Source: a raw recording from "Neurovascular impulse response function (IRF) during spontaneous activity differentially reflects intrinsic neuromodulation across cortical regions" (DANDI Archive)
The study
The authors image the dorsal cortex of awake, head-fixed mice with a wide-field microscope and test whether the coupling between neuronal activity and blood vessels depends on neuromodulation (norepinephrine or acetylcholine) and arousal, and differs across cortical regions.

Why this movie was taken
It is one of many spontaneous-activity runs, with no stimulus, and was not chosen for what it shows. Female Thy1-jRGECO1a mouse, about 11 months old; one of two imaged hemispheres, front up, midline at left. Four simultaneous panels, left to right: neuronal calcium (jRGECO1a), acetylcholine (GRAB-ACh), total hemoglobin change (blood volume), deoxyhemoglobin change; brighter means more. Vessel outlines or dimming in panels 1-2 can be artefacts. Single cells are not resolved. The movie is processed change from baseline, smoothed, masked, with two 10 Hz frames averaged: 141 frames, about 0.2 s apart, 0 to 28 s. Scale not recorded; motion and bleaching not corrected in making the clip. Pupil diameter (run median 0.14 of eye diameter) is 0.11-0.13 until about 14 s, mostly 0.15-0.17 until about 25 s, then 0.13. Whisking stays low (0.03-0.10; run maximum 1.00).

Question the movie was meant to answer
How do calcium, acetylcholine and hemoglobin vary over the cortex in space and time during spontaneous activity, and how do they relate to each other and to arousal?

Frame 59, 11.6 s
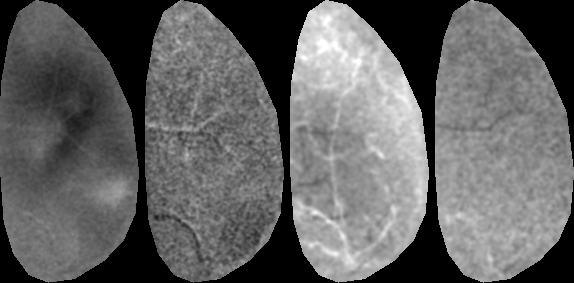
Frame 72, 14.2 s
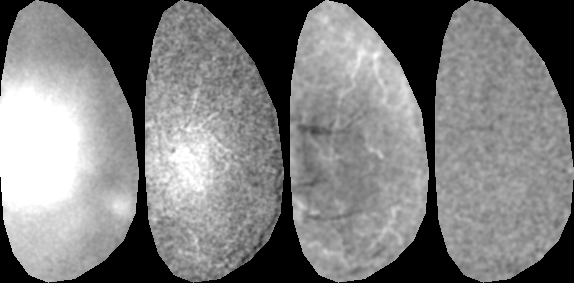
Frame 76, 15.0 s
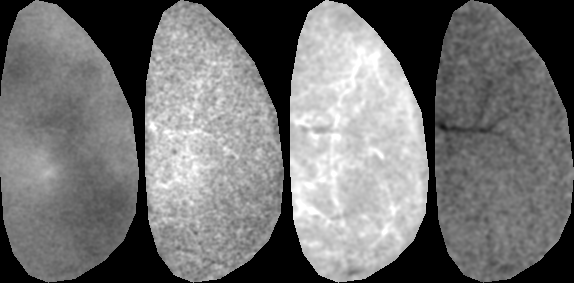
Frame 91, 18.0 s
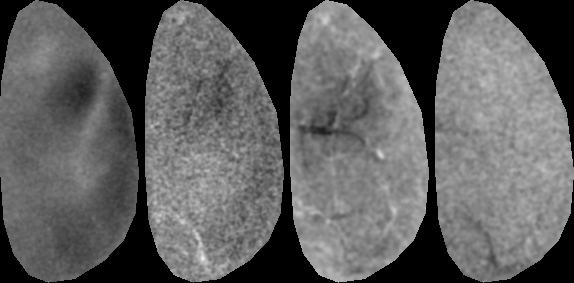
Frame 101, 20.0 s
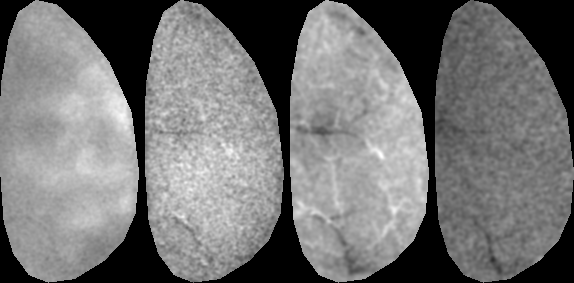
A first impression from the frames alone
Two large, smooth, sub-second neuronal discharges that ignore area borders, 1.8 s apart at the onset of pupil dilation. Seen: at 14.2 s calcium saturates over a smooth dome covering about a quarter of the hemisphere. It shrinks to a medial core by 14.4 s and is gone by 14.8 s. A weaker, broader event over similar territory follows at 16.0 s. Every other activation in the run is patchy and keeps to recognisable territories. Known: brief, large interictal-like events occur in some GCaMP6 lines (PMC5604087). Inference: these could be interictal-like discharges, an arousal-linked or hippocampus-coupled medial burst, or a strong cortical up-state onset. The smooth shape also fits scattered light from a compact or deep source. If such events are common, they would dominate any coupling estimate from this mouse.

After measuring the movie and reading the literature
One brief midline calcium flash, then local hyperaemia
Once in a 28-second clip from one mouse, a quarter of the imaged half of the cortex, beside the midline, flashed in calcium for about half a second and local blood volume then rose; this is very probably neuronal, but whether it was an epilepsy-like spike or a large normal burst is untested because there was no electrical recording.

The tests that would decide the cause could not be run: no electrical recording, no view of the other hemisphere, no unclipped or raw frames, and only 28 s of the run. What follows is one event in one mouse.

The first reader saw two smooth discharges. One of the two holds. At 14.2 s calcium jumps across medial and central cortex and clips a quarter of the masked hemisphere; outside this event no frame clips more than 4%. The core is near 1% again 0.6 s later. The event at 16.0 s builds over two frames, lies further back and more lateral, is notched and barely clips: a broad, structured activation. That the first dome ignores area borders is unproven.

It is very probably neuronal. Blood volume under the dome rises over the next second, more than elsewhere, and deoxyhemoglobin falls locally. Part of that rise is hemisphere-wide, and the local trace was drifting up slightly beforehand. A stray flash of light would not explain the vascular response or the shrinking decay, but raw frames were not available.

Its size is uncertain. The display clips it. The green panel shows the dome unclipped, and converting it gives 13-19% or 7-9% calcium depending on the slope. Known red-to-green crosstalk is 3-9%, so some real acetylcholine signal may be included; the green residual stays slightly positive for 13 frames.

Smoothing by one pixel and averaging two 10 Hz frames cannot make this dome, though averaging hides its sub-0.2 s course. Clipping exaggerates its smoothness and hides its peak. The excerpt was chosen for pupil variation, so its frequency is unknown.

The isolated smooth dome recurs in 0 of 5 other movies. Brief steps over more than half the hemisphere occur in 2 of 5, both other mice; one has a green copy but a sharp frontal border. The same mouse's other run has no match. I therefore prefer a large physiological burst, at about 50%, and keep an interictal-like spike at about 30%. Published spikes recur at 0.1-0.5 Hz, are mostly antero-lateral, and were absent in two of two Thy1-GCaMP6s mice. Against my reading: the event is an outlier within its clip and could exceed 10%.

The pupil is tiny in this run (median 0.14; 0.54 in this mouse's other run) and widens in the next bin, but the best look-alike came at a pupil of about 0.62, so a low-arousal cause is untested.

The source paper could not be found; the record mentions nothing like this. The nearest paper opened is PMC5604087. What is left as new is small: one medial flash with hyperaemia in a red-indicator Thy1 mouse, of unproven kind.

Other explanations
(1) Interictal-like discharge, about 30%. Test needed: LFP; not available. For: brief, wide, outlier in area, prompt local hyperaemia, possibly above 10%. Against: published events recur at 0.1-0.5 Hz, are stereotyped and mostly antero-lateral (PMC5604087); here 1 medial event in 28 s (0.04 Hz) and none in 37 s of the same mouse's other run; the one Thy1 line tested there was 0/2.
(2) Hippocampus-linked or scattered deep signal, about 10%. Test needed: depth or hippocampal LFP. For: smooth dome beside the midline; highest line expression is hippocampal. Against, weakly: the blue-excited dome is strong (slope 0.21; other broad events 0.16-0.23), and the vascular change is in the surface maps. My fits could not give depth.
(3) Light leak, illumination, motion or splice, about 7%. A stray flash could affect the dim fluorescence channels more than bright reflectance, so unmoved hemoglobin maps alone do not exclude it. Against: decay over 3 frames while shrinking, and a delayed, co-localised HbT rise and HbR fall. Vessel embossing in frames 73-75 shows slight movement, which would not make a dome. Raw frames were not available.
(4) Real local ACh release as well (can coexist with 1 or the preferred reading), undecided. After regression on calcium history and local hemoglobin, the green residual is +1.16, +0.40, +0.20 in frames 72-74 and stays positive in all of frames 72-84 (up to +0.33; residual SD elsewhere 0.11). The first two frames use clipped calcium and cannot be interpreted; the later positive run is small and autocorrelated but goes against pure crosstalk.

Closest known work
PMC5604087 (opened), nearest: brief, large widefield calcium flashes corresponding to LFP spikes in GCaMP6 lines. Same: brief, large, wide. Differs: Cre/tTA GCaMP6 lines, recurrent, mostly antero-lateral, nearly always bilateral, LFP-backed; Thy1 GP4.3 0/2. Left as new here: one medial flash in a Thy1-jRGECO1a mouse with simultaneous local hyperaemia, of unproven kind.
PMC6181368 (opened by passages): Thy1-jRGECO1a lines, hippocampal expression highest; passages returned report no epileptiform activity.
PMC11177117 (opened by passages): 3-9% jRGECO1a crosstalk into the GRAB channel.
PMC9876570 (opened by passages): awake ripple-linked retrosplenial voltage deactivation and glutamate activation; no large calcium dome in the passages read.
PMC7758068 (abstract only): head-fixed mice often fall asleep; large HbT increases in sleep.
PMC5550430, PMC8343016 (abstracts only): induced seizures and interictal events in V1 by calcium imaging; acute ictal calcium and hemodynamics.

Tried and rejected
Gaussian and Lorentzian fits of the dome from unsaturated calcium pixels fitted poorly (event 1 R2 0.60-0.76): no depth claimed. Low-rank explainability did not separate event 1 from ordinary events: it neither supports a distinct event nor rules one out. A cross-movie search for focal green-channel steps found larger steps than ours elsewhere (1.35 here; up to 1.95, 2.03, 1.90 and 2.41 in four of the five others), so the green step is an outlier only within this clip; many of the others are vein, edge or frontal signals. Sleep/pupil literature was not searched (limit reached). My earlier statement that all five movies have similar or larger medial steps was too wide and is withdrawn: 3 of 5 exceed the clipped lower bound.

